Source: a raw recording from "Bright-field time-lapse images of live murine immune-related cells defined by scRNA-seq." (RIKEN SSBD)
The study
The depositors filmed single live mouse cells, isolated each with an automated cell picker and profiled it by single-cell RNA sequencing, which gave each cell its type. One set covers three cell lines (T cell, leukemia, hematopoietic progenitor), apparently imaged as a mixture (inferred from the file name); another covers primary blood CD4+ T, CD8+ T and B cells.

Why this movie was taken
It is one of many recordings that pair a cell's label-free appearance over time with its sequenced type. This cell was assigned to the T cell line. Greyscale bright field, Nikon Ti2-E inverted microscope, 20x objective, one focal plane; brightness is optical contrast and depends on focus, not a reporter. 30 frames, 1 min apart, 0 to 29 min. The field is a 32 x 32 µm crop, enlarged 4x to 0.08 µm per pixel, with fixed contrast and no frames dropped or averaged. The crop appears re-centred on the cell in each frame (inferred), so travel across the dish cannot be read. No treatment or control is recorded; medium, temperature and substrate are unknown. The recording was not chosen for any event.

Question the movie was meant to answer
What do the outline, size and internal texture of a live T-line cell look like in bright field, and do they change over 29 min?

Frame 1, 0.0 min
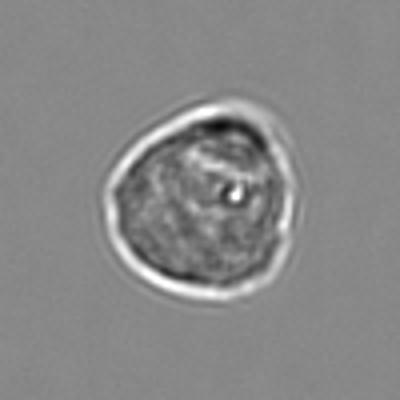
This is a single mouse T-line cell, a lymphoblast-like cell that grows in culture. In such cells a large nucleus typically fills most of the volume, leaving a modest cytoplasm with mitochondria, vesicles and sometimes lipid droplets. Beneath the plasma membrane, an actin-myosin cortex holds the cell round, and local changes in its tension or in actin assembly produce bulges, ruffles or a polarised front and rear. Nothing is labelled, so contrast comes from refractive index and focus. The recording asks how far outline, size and texture vary over half an hour in a cell whose type is known from its RNA.

The cell now looks intact and probably alive: its edge is continuous and sharply refractile, its interior is finely mottled, and no blebs or fragments surround it. At roughly 13–15 µm across it is much larger than a resting primary T cell (about 6–8 µm), as expected of a growing line. The cortex is not uniformly tensed, because the outline is a rounded triangle with a blunt, dark-edged corner and a small notch on one flank. That corner could be a protrusion or simply a thicker region. Just inward lies a compact, highly refractile granule, perhaps a lipid droplet or vesicle. The nuclear boundary cannot be traced with confidence, and one frame cannot show whether the asymmetry is lasting polarity or passing deformation.

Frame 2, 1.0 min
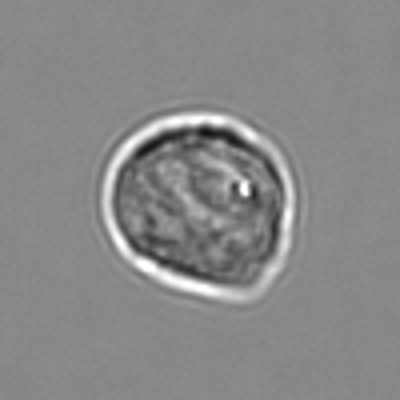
The cell is remodelling its cortex within a minute, so the first corner was a passing deformation, not a stable front. That corner has relaxed into a smooth arc, and a new blunt point now projects about a third of the way round the outline, at the other end of the flank that carried the notch. In-plane rotation does not explain the swap, because the refractile granule and the pale streak beside it keep nearly the same position and orientation.

The likely cause is a shift in the balance of actomyosin tension and actin assembly: the cortex pulls in or rounds up at one place while another yields or is pushed outward. In other lymphocytes such changes take seconds to minutes. The overall size is about the same, arguing for redistribution of contents rather than swelling. The granule moved only about 1 µm relative to the cell. The finer mottling has rearranged, perhaps through cytoplasmic flow, but slight rolling or a focus change could do the same.

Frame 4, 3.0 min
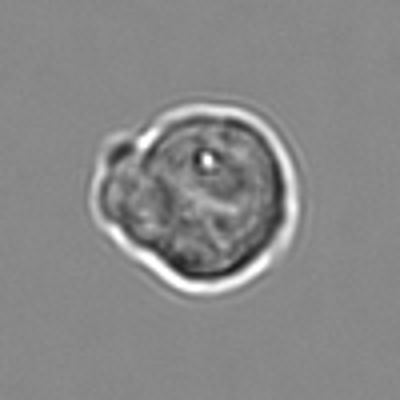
The cell is now polarising, at least briefly, by pushing part of its contents into a single broad lobe while the rest rounds up. The earlier point had gone a minute ago, when the side that is now the lobe was only a blunt taper with a flattened flank. Since then a lobe several micrometres wide has emerged, set off by a sharp notch on one shoulder and a shallower one on the other.

Contraction of the cortex around the body probably squeezes cytoplasm into a more yielding region, perhaps helped by actin assembly. Mottled texture fills the lobe, so it probably contains organelles and is not a fresh, clear bleb. The dark knob at its shoulder may be a ruffle or small bleb. The stiff nucleus may lie in the round body, but its edge is not resolved.

The refractile granule has shifted about 3–4 µm, through internal flow or rolling. Without visible travel, the lobe could be a leading pseudopod or a uropod-like rear.

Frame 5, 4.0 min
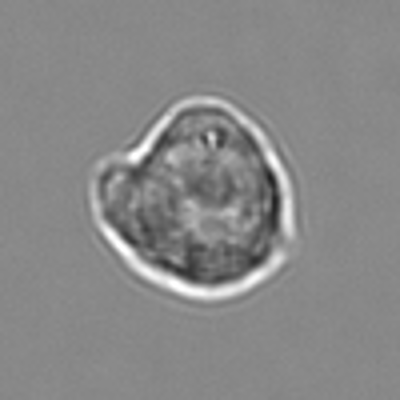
The cell is spreading its deformation over several regions instead of committing to the single lobe. The lobe persists but is merging with the body: the shallow shoulder has smoothed into a continuous arc, while the sharper notch remains, now more open. The dark knob has vanished, which fits a short-lived ruffle or bleb, although it may have left the focal plane. Meanwhile the neighbouring side of the body, round a minute ago, has flattened along both flanks into a blunt dome, and a small corner has appeared on the far side from the lobe.

Cortical tension has probably eased around the lobe's base and been redistributed, letting cytoplasm bulge at the dome. The refractile granule shifted almost 2 µm toward the dome, consistent with flow in that direction, but its dimmer, split appearance suggests it also changed depth, so rolling may contribute. With overall size similar, this looks like reshaping at roughly constant volume. The polarity suggested earlier remains weak and unsettled.

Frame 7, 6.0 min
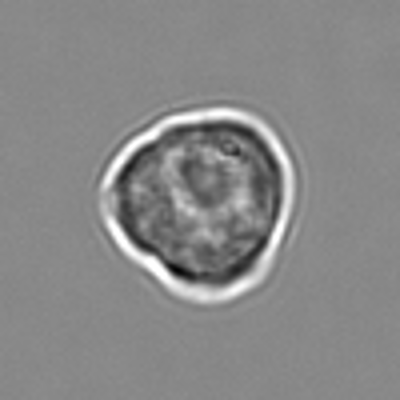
The cell is withdrawing its lobe and rounding up, so the polarity seen at 3 min did not develop into a lasting front or rear. By 5 min the lobe had narrowed to a small point, the far-side corner had smoothed away and the dome had broadened. Now only a blunt shoulder with a faint tip marks the lobe site, and the deep notch has become a shallow dent.

Cortical contraction around the lobe, probably with loss of outward actin pushing, would return its contents to the body. Tension is still uneven, because a new shallow indentation has deepened on the lobe's other flank. The slightly more compact outline with a thicker dark rim fits a taller, rounder cell, though focus could contribute.

The granule has moved another 1–2 µm and now looks like a small dark ring, consistent with a depth change. A darker central patch, perhaps nucleolar or a nuclear fold, stayed nearly in place, which argues against large whole-cell rolling over this interval.

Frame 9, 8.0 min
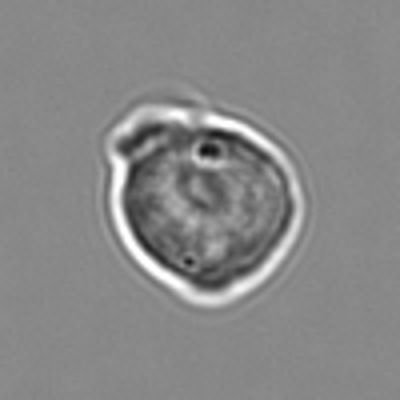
The cell has not settled into roundness after all: it is making short-lived bulges at successive sites along the same side. At 7 min a small, paler bulge stood out at the old lobe site, with a dark arc separating it from the mottled body, as if membrane or fluid cytoplasm had moved out ahead of the organelles. By 8 min that site was a smooth arc and a broader, folded protrusion had appeared several micrometres along the edge. A faint outer fringe suggests part of it lies out of focus.

This resembles blebbing, perhaps with ruffling: internal pressure pushes out weak cortex, then actomyosin retracts it. The bulge may have travelled along the edge, or a new one formed. Simple in-plane rotation is unlikely, because the granule shifted almost 2 µm the opposite way round, toward the protrusion, and the central patch moved only about 1 µm.

The granule is now dark and paired, and a second dark spot is visible near the opposite edge; depth changes could explain both without new organelles forming.

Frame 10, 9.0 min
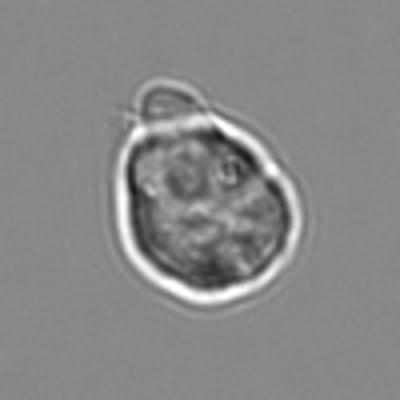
The cell has now formed a distinct bleb, the clearest evidence so far that pressure is pushing membrane away from a weak or detached stretch of cortex. A smooth dome about 5–6 µm wide and 3 µm high projects from the active side. Its interior is pale and nearly free of mottling, so it probably holds fluid cytoplasm with few organelles, unlike the textured lobe at 3 min. The sharp boundary across its base could be old cortex or simply the body's edge in projection.

The faint fringe at 8 min lay along almost the same arc, so the dome may already have been partly present, but thinner or out of focus. The folded corner beside it has smoothed away, while a thin spike remains at the base and a small notch has formed on the neighbouring flank.

The granule moved about 2 µm away from the bleb and dimmed, whereas the ring-like patch shifted toward it. Internal flow or rolling with depth changes could explain this, but not simple in-plane rotation. A single bleb does not indicate death, since the body remains intact.

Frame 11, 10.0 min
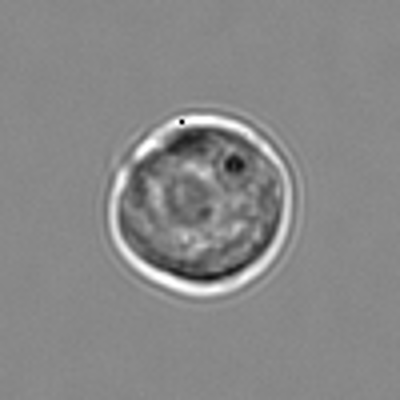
The cell has taken back its bleb within a minute and is rounding up, which suggests that the weak stretch of cortex was repaired rather than left to fail. In other blebbing cells, expansion stops after 10–30 s, a cortex reforms beneath the bare membrane and then pulls it in over 1–2 min [PMC4632591], and the same probably happened here. The dome is gone and the edge there is a smooth arc. A dark crescent just inside it could be gathered membrane and recovering cortex, or a remnant of the bleb lying over the body out of focus. Repair looks incomplete next to it, where a shallow dent breaks the rim near the bleb's old base.

The body is now compact, about 14 µm across, and its projected area is several percent smaller than a minute ago even though the bleb's contents came back. General contraction into a taller, rounder shape would do this, though some volume loss or a focus change cannot be excluded. The ring-like patch has moved about 1.5 µm back toward the centre, as if contents were relaxing away from the bleb site. The granule moved only about 1 µm but is now a single dark spot, so it probably changed depth.

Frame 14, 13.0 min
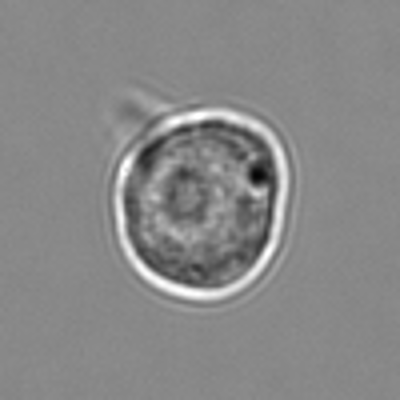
The cell keeps pushing out from the same side, so any repair at 10 min was probably only local or temporary. By 11 min a small, blurred protrusion had emerged from the dent left beside the old bleb, which suggests the cortex there was still weak. A minute later it was gone, and the neighbouring flank had swollen into a broad bulge with a paler, thinner edge. That bulge has now been drawn in, while a faint, fan-shaped projection extends about 4 µm from near the dent.

The body's rim runs almost unbroken beneath the new projection, so it probably leaves the cell above or below the focal plane. It could be a ruffle or thin lamella driven by actin assembly, or another bleb. Recurrence on one side hints at a loose polarity, though no lasting front is visible.

The granule has drifted about 2 µm, almost to the rim of the flank roughly a quarter-turn away from the projection, while the ring-like patch has barely moved. That favours local flow over whole-cell rolling and is compatible with a nucleolus, but does not prove it.

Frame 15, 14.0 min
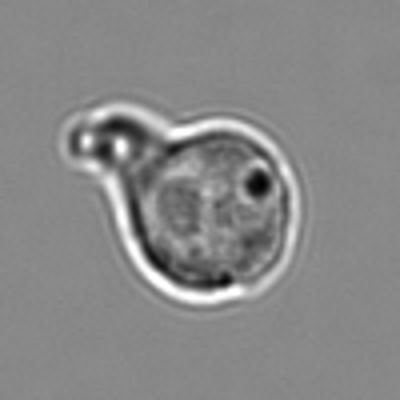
The cell is now strongly polarised in shape, with a thick, knobbed projection reaching about 6 µm from its active side. Where the faint fan lay at 13 min, the body's rim now opens into a tapered neck, so that fan was probably an early or out-of-focus part of this projection, making a thin lamella less likely.

Cortical contraction around the body probably drives cytoplasm into the neck, while constrictions divide the projection into two knobs. The bright spots inside probably arise because each rounded knob acts as a small lens, so they need not be organelles. The hand-mirror outline resembles a T-cell uropod, but without travel or markers a pseudopod or clustered blebs remain possible.

On the opposite lower flank, a paler, thinner-rimmed stretch begins at a dark spot and notch, perhaps a shallow bleb where the cortex has yielded. The granule hardly moved but looks larger, probably through a depth change. The ring-like patch stayed within the body, shifting only about 1 µm, so the deep interior was little displaced.

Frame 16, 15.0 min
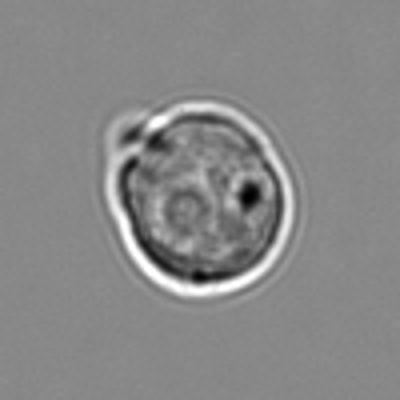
The cell has withdrawn most of its knobbed projection within a minute, so the hand-mirror shape was transient and a stable uropod now looks unlikely. Only a faint cap, about 2 µm high, remains over a break in the rim, with a dark patch just inside. These could be folded membrane and contracting cortex at the old neck. The cap is blurred, so part of the projection may have tilted out of focus. Still, the body has rounded and widened by roughly 1 µm along one axis, as expected if actomyosin pulled cytoplasm back in.

The thin-rimmed stretch on the opposite flank has regained a thick, continuous edge, consistent with cortical repair there too. The dark spot at its end now sits about 2 µm further along the rim. The granule and ring-like patch both shifted away from the projection side relative to the body, which fits returning cytoplasm, though slight rolling could contribute. The patch is now a clearer ring about 3–4 µm wide: a nucleolus or vacuole is possible, but focus may have sharpened it.

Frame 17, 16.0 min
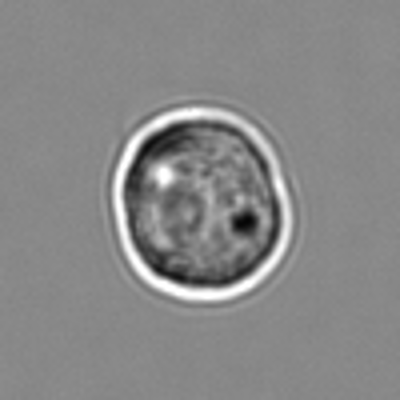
The cell has finished withdrawing its projection and rounded up, with the neck closed into a continuous, strongly refractile rim. The cap and the break in the rim are gone, so the whole knobbed projection came and went within about three minutes. Complete retraction without visible loss of material suggests that the cortex can still recover. A layered dark crescent just inside the old neck resembles the one left at 10 min, and may be folded membrane or contracting cortex.

A bright spot about 1.5 µm wide has appeared some 2–3 µm inside that site. It could be a vesicle or droplet carried in with returning cytoplasm, or a last knob folded over the body and acting as a lens.

The granule moved about 2 µm along the opposite side, while the ring-like patch barely shifted, again favouring local flow over whole-cell rotation. The ring is less distinct, probably through a small depth change. A shallow dent on the granule's flank shows tension is not fully even.

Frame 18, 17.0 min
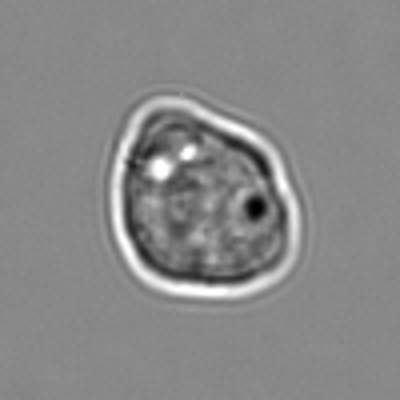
The cell is pushing out again where it had just closed its neck, so the rounding at 16 min was a pause and this part of the cortex probably remains the easiest to deform. A broad, blunt bulge now extends about 1.5 µm beyond the former edge, with a thinner dark rim than the body. Layered arcs inside it could be old cortex left behind as membrane moved out, as in a bleb, or folds of membrane unfolding. A small dark break marks one shoulder of its base.

The adjoining flank has flattened, the granule-side dent persists, and the body beyond it has bulged slightly, so tension is uneven around the whole cell.

The bright spot has barely moved, and a second, smaller one has appeared beside it. Its persistence fits a vesicle or droplet, but paired lensing folds from the earlier knobs remain possible. The granule moved about 1.5 µm and looks rounder, while the central ring has faded, probably through depth changes.

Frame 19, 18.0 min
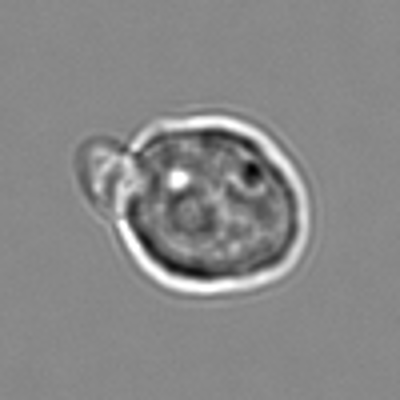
The cell has drawn in the broad bulge and put out a pale protrusion, about 6 µm wide and 4 µm high, through a gap in its rim. The thin edge and lack of body-like mottling suggest fluid cytoplasm, as in a bleb, while the bright streaks inside could be folded membrane or remnants of old cortex. A thin ruffle, or a lobe lying partly out of focus, would look similar. Contraction probably still drives the outflow, because the rest of the body has become smoother and the granule-side dent has gone.

The granule moved about 3 µm along the edge, through roughly the same 45° as the displacement from old bulge to new protrusion. The peripheral layer could therefore have turned and carried the same weak site around. The cell did not rotate as a whole, however, because the larger bright spot kept its bearing and moved about 1–1.5 µm inward, and the ring-like patch shifted only about 1 µm; cortex may instead have opened anew at the earlier shoulder break. The ring is clearer again, probably from focus. Only one bright spot remains, so the pair's identity is uncertain.

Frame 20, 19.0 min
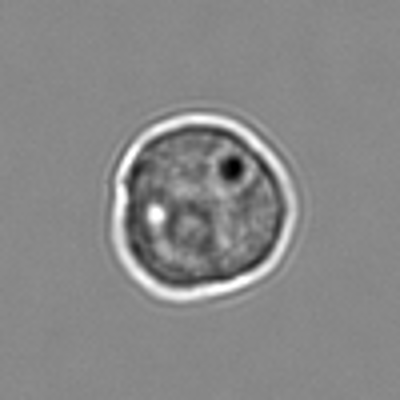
The cell has withdrawn its pale protrusion within a minute and resealed the rim, another complete bleb-like cycle in which cortex probably reassembled under the bulged membrane and contracted. A thick edge now runs across the old gap, leaving only a small nick that may mark the closed neck. The body remains about 15 µm across and is rounder, with a slightly flattened lower flank, so contents returned without visible loss, although one plane cannot measure volume.

The bright spot shifted about 3 µm, while the granule and ring-like patch each shifted about 1 µm relative to the body, all in the same rotational sense. Their unequal angles suggest circulating cytoplasm, perhaps with some rolling. If the nick is the old neck, the surface turned little.

The bright spot stayed compact while the protrusion disappeared, which favours a vesicle or droplet over the folded knob suggested earlier. It and the dark, larger-looking granule could be similar bodies at different depths, since focus can reverse their contrast.

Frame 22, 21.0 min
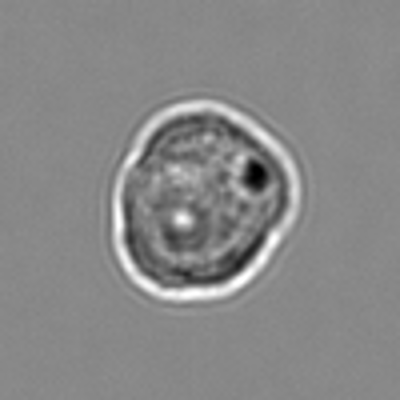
The cell has stopped making narrow protrusions and is deforming as a whole, with two shallow dents on roughly opposite flanks giving it a weak waist. One dent lies just along the rim from the nick left at 19 min, where the rim was stepped and unevenly bright a minute ago. The other has newly formed on the lower flank. The granule-bearing part between them has bulged by about 1 µm, lengthening the cell to roughly 16 µm.

Local cortical contraction at the dents probably pushes cytoplasm into this broad bulge; its thick, continuous edge and mottled texture make a membrane-only bleb less likely. Nothing here indicates division: the waist is shallow, and no spindle or chromosome plate can be seen.

The granule moved about 2 µm toward the bulging edge, consistent with that flow. The bright spot now overlaps the ring-like patch, about 2 µm further inward, but the ring's own pale centre could have contributed, so its identity is less secure. The ring itself barely moved, again arguing against whole-cell rotation.

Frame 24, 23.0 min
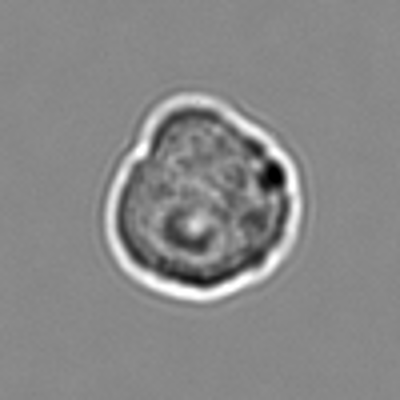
The cell is squeezing its contents into a textured lobe, so the broad granule-side bulge of 21 min has given way to renewed pushing beside the nick. A minute ago the neighbouring end was tapering, with a dark line running inward from the nick's dent, perhaps folded membrane or contracting cortex. That dent is now a sharp notch, and the taper has become a dome about 7–8 µm wide, bounded by a shallower dip on its other shoulder. Mottling and a thick rim suggest that cortex and organelles moved out together, as in the lobe at 3 min, rather than bare membrane as in the bleb.

The earlier lower-flank dent first flattened, then a smaller dip formed nearby, so contraction sites keep changing.

The granule moved along the edge and partly back, and now presses against a locally bulged rim. The bright spot dimmed and shifted by 1–2 µm within the nearly stationary dark ring, so it is more likely a vesicle or droplet overlapping the ring than the ring's own pale centre, although tilting could also offset the two.

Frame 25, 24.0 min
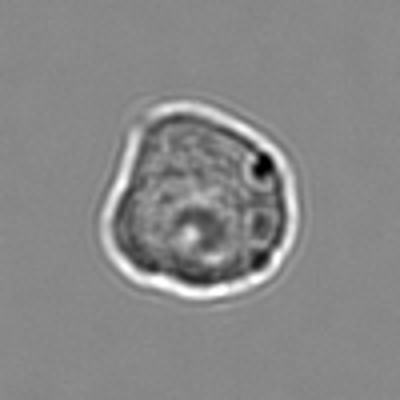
The cell is relaxing the constriction at the base of its textured lobe, letting the lobe widen and merge with the body. The sharp notch has opened into a long, shallow concavity, while the shoulder above it has moved out by about 1 µm and the lobe's tip has drawn back by about 0.5–0.7 µm. Contents were therefore probably redistributed sideways as tension eased at the notch, much as the 3 min lobe merged at 4 min. The rim fades at the new shoulder, with a faint fringe just outside, so the cortex may be thin there or a small protrusion may be starting out of focus.

Tension has also shifted elsewhere: the granule-side rim is smoother, while a new dent marks the lower flank.

The granule moved only about 1 µm. A second, fainter dark body with a pale surround now stands out 4–5 µm further along the same side, perhaps a similar vesicle or droplet coming into focus. The dark arc that lay on one side of the bright spot now lies on the other, which fits two separate structures, although tilting or focus could also explain it. A second, weaker bright spot has appeared nearly 3 µm away, between the ring and the lower flank.

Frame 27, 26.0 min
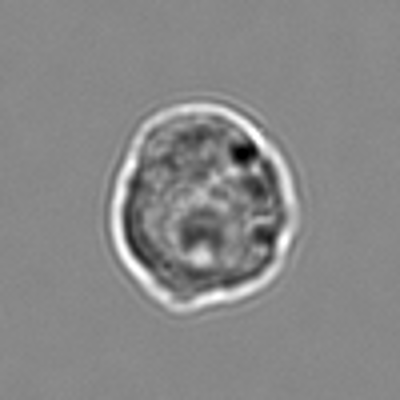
The cell has absorbed its textured lobe and moved its protrusive activity to the lower flank. A minute ago the lobe's faded shoulder had regained a continuous rim, so the small protrusion suspected there did not develop. The old concavity is now nearly flat. Meanwhile a narrow spike, about 3 µm long, grew beside the lower-flank dent, and by now it has broadened into a blunt, continuous-rimmed point.

Contraction at the dent probably folded the cortex or squeezed a little cytoplasm through a weak spot, and the body then filled in behind it. An actin-supported projection or a membrane tether held at an adhesion would look similar, and the re-centred crop hides any pulling. The cell is slightly narrower and no shorter, about 16.5 by 14.5 µm, consistent with redistribution rather than volume loss.

Only one bright spot remains, between the dark central patch and the lower flank. The first spot may have moved there by about 2 µm, or it may have faded as the second one brightened, so its identity is no longer certain. The patch itself stayed nearly put and its middle is now dark, which supports two separate structures, although tilting could contribute. A shallow dip has formed near the granule, so tension remains uneven.

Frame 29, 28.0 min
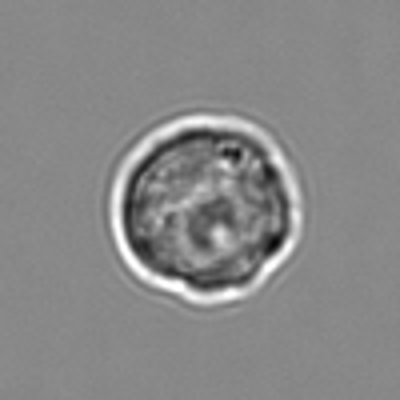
The cell has pulled in its lower-flank point and rounded up again, so that projection was as temporary as the earlier ones. Within a minute a sharp notch replaced the point, while the neighbouring stretch that had been dented pushed outward. This became a shallow bulge 6–7 µm wide, and a second dent has now sharpened its other side. Local cortical contraction at the two dents probably squeezes cytoplasm between them; the thick, continuous rim argues against a bare-membrane bleb.

The body shortened by more than 1 µm to about 15 µm while its width hardly changed, so its projected area fell by about 5%. With a thicker rim, this is as expected if tension evened out and the cell became taller, though focus may contribute.

The granule moved about 1 µm in the same rotational sense as the point-to-bulge shift, but a dark spot about a quarter-turn along the same side kept its bearing and moved slightly outward, so simple in-plane rotation is unlikely. The bright spot returned about 2 µm inward and is again partly enclosed by the dark patch. Vesicle movement or tilting of one composite structure could both explain this.

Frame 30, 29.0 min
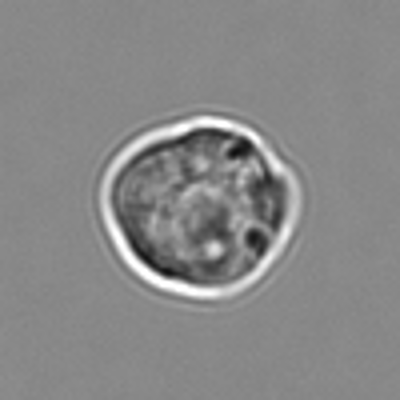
The cell is redistributing its contents again rather than settling into roundness. The lower-flank bulge is gone and its two dents have merged into a smooth, thick rim. Shallow dents now bound a blunt dome on the far side of the body, and the end beside it has pushed out by about 1 µm, so the cell is longer and slightly narrower at about 16 by 15 µm. Beyond the sharper dent the rim is dimmer, so the cortex may be yielding there, or that edge may have tilted out of focus.

One dark granule moved about 1 µm along the domed side, while the other came slightly inward and now shows a pale surround, suggesting a vesicle or droplet. The bright spot moved outward to the edge of the dark patch, again favouring two separate structures. These differing directions fit internal flow better than simple rotation.

Across 29 min, outline and texture changed every minute, but size stayed near 14–16 µm and no lasting polarity, division or breakdown appeared.

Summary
This T-line cell kept changing shape at a fairly steady size, probably because an actomyosin cortex contracted unevenly around pressurised cytoplasm. The first corner vanished by 1 min, and a textured lobe emerged at 3 min and was largely withdrawn by 6 min. One side then stayed especially active. A folded protrusion with a faint outer fringe at 8 min gave way to a pale, bleb-like dome at 9 min, which was gone at 10 min. The body was most compact from 10 to 12 min. A faint fan at 13 min became a knobbed projection about 6 µm long at 14 min, was reduced to a blurred cap at 15 min and had disappeared by 16 min. Another pale protrusion appeared at 18 min and was gone at 19 min.

Later the cell made broader deformations: a weak waist at 21 min, a textured lobe at 23 min, a lower-flank spike at 25 min that was a blunt point at 26 min, and shallow dents at 29 min. Granules and mottling shifted throughout, probably by cytoplasmic flow with some rolling, while the central dark patch generally moved less. The cell kept recovering a continuous rim, with no division, fragmentation or lasting front.

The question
The movie answers the question clearly for outline, but only partly for size and texture. The cell has a sharp, refractile edge, and its outline ranges from a rounded triangle (0 min) through folded or capped forms (8, 15 min) to a waisted or shallowly dented body (21, 29 min). Its body stays about 14–16 µm across. Its projected area varied by up to about 10% either way, smallest at 10–12 min and largest at 22–26 min, without steady growth or shrinkage, but one focal plane cannot measure volume. Its interior is mottled, with refractile granules and a central patch that is ring-like at 15 min. Texture clearly changes, but focus, tilt and real movement cannot be fully separated. One cell cannot show which features typify the line. Two other T-line recordings stayed rounder (length at most 1.2 times width, against almost 1.4 here) and showed no comparable long projection, so this much activity is not a fixed feature of the type.

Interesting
1. The cell protruded repeatedly from one side between about 3 and 18 min, mostly within a quarter of the outline. A persistently weak cortex or loose polarity could explain this. I am fairly confident of the recurrence, but not that it was the same surface patch, because the cell may have turned. Imaging F-actin, myosin and ezrin with a surface landmark would test it.

2. The cell made pale, smooth domes (9, 18 min) and textured lobes (3, 23 min), suggesting that membrane sometimes detaches from cortex and sometimes moves out with it. Each pale dome was gone at the next frame, which fits the 1–2 min retraction of blebs in other cells [PMC4632591]. Confidence is moderate. Membrane and actin markers at one-second intervals, with myosin or Arp2/3 inhibition, could separate bleb-like from actin-driven protrusion.

3. The refractile granule was bright-centred at 0 min, hard to see at 5–7 min and dark at 8 min, so its continuity is inferred. A bright spot was present from 16 min, and a second dark body from about 24 min. Droplets or vesicles changing depth seem likelier than new organelles; bright and dark bodies together must differ in depth or in refractive index. The central patch, 3–4 µm wide, is much smaller than the round body about 7 µm wide, probably the nucleus, in another T-line recording, so a nucleolus is plausible. Confidence in identity is low. Z-stacks with lipid-droplet and lysosome dyes would identify the granules, and DNA and nucleolar dyes would test the patch.

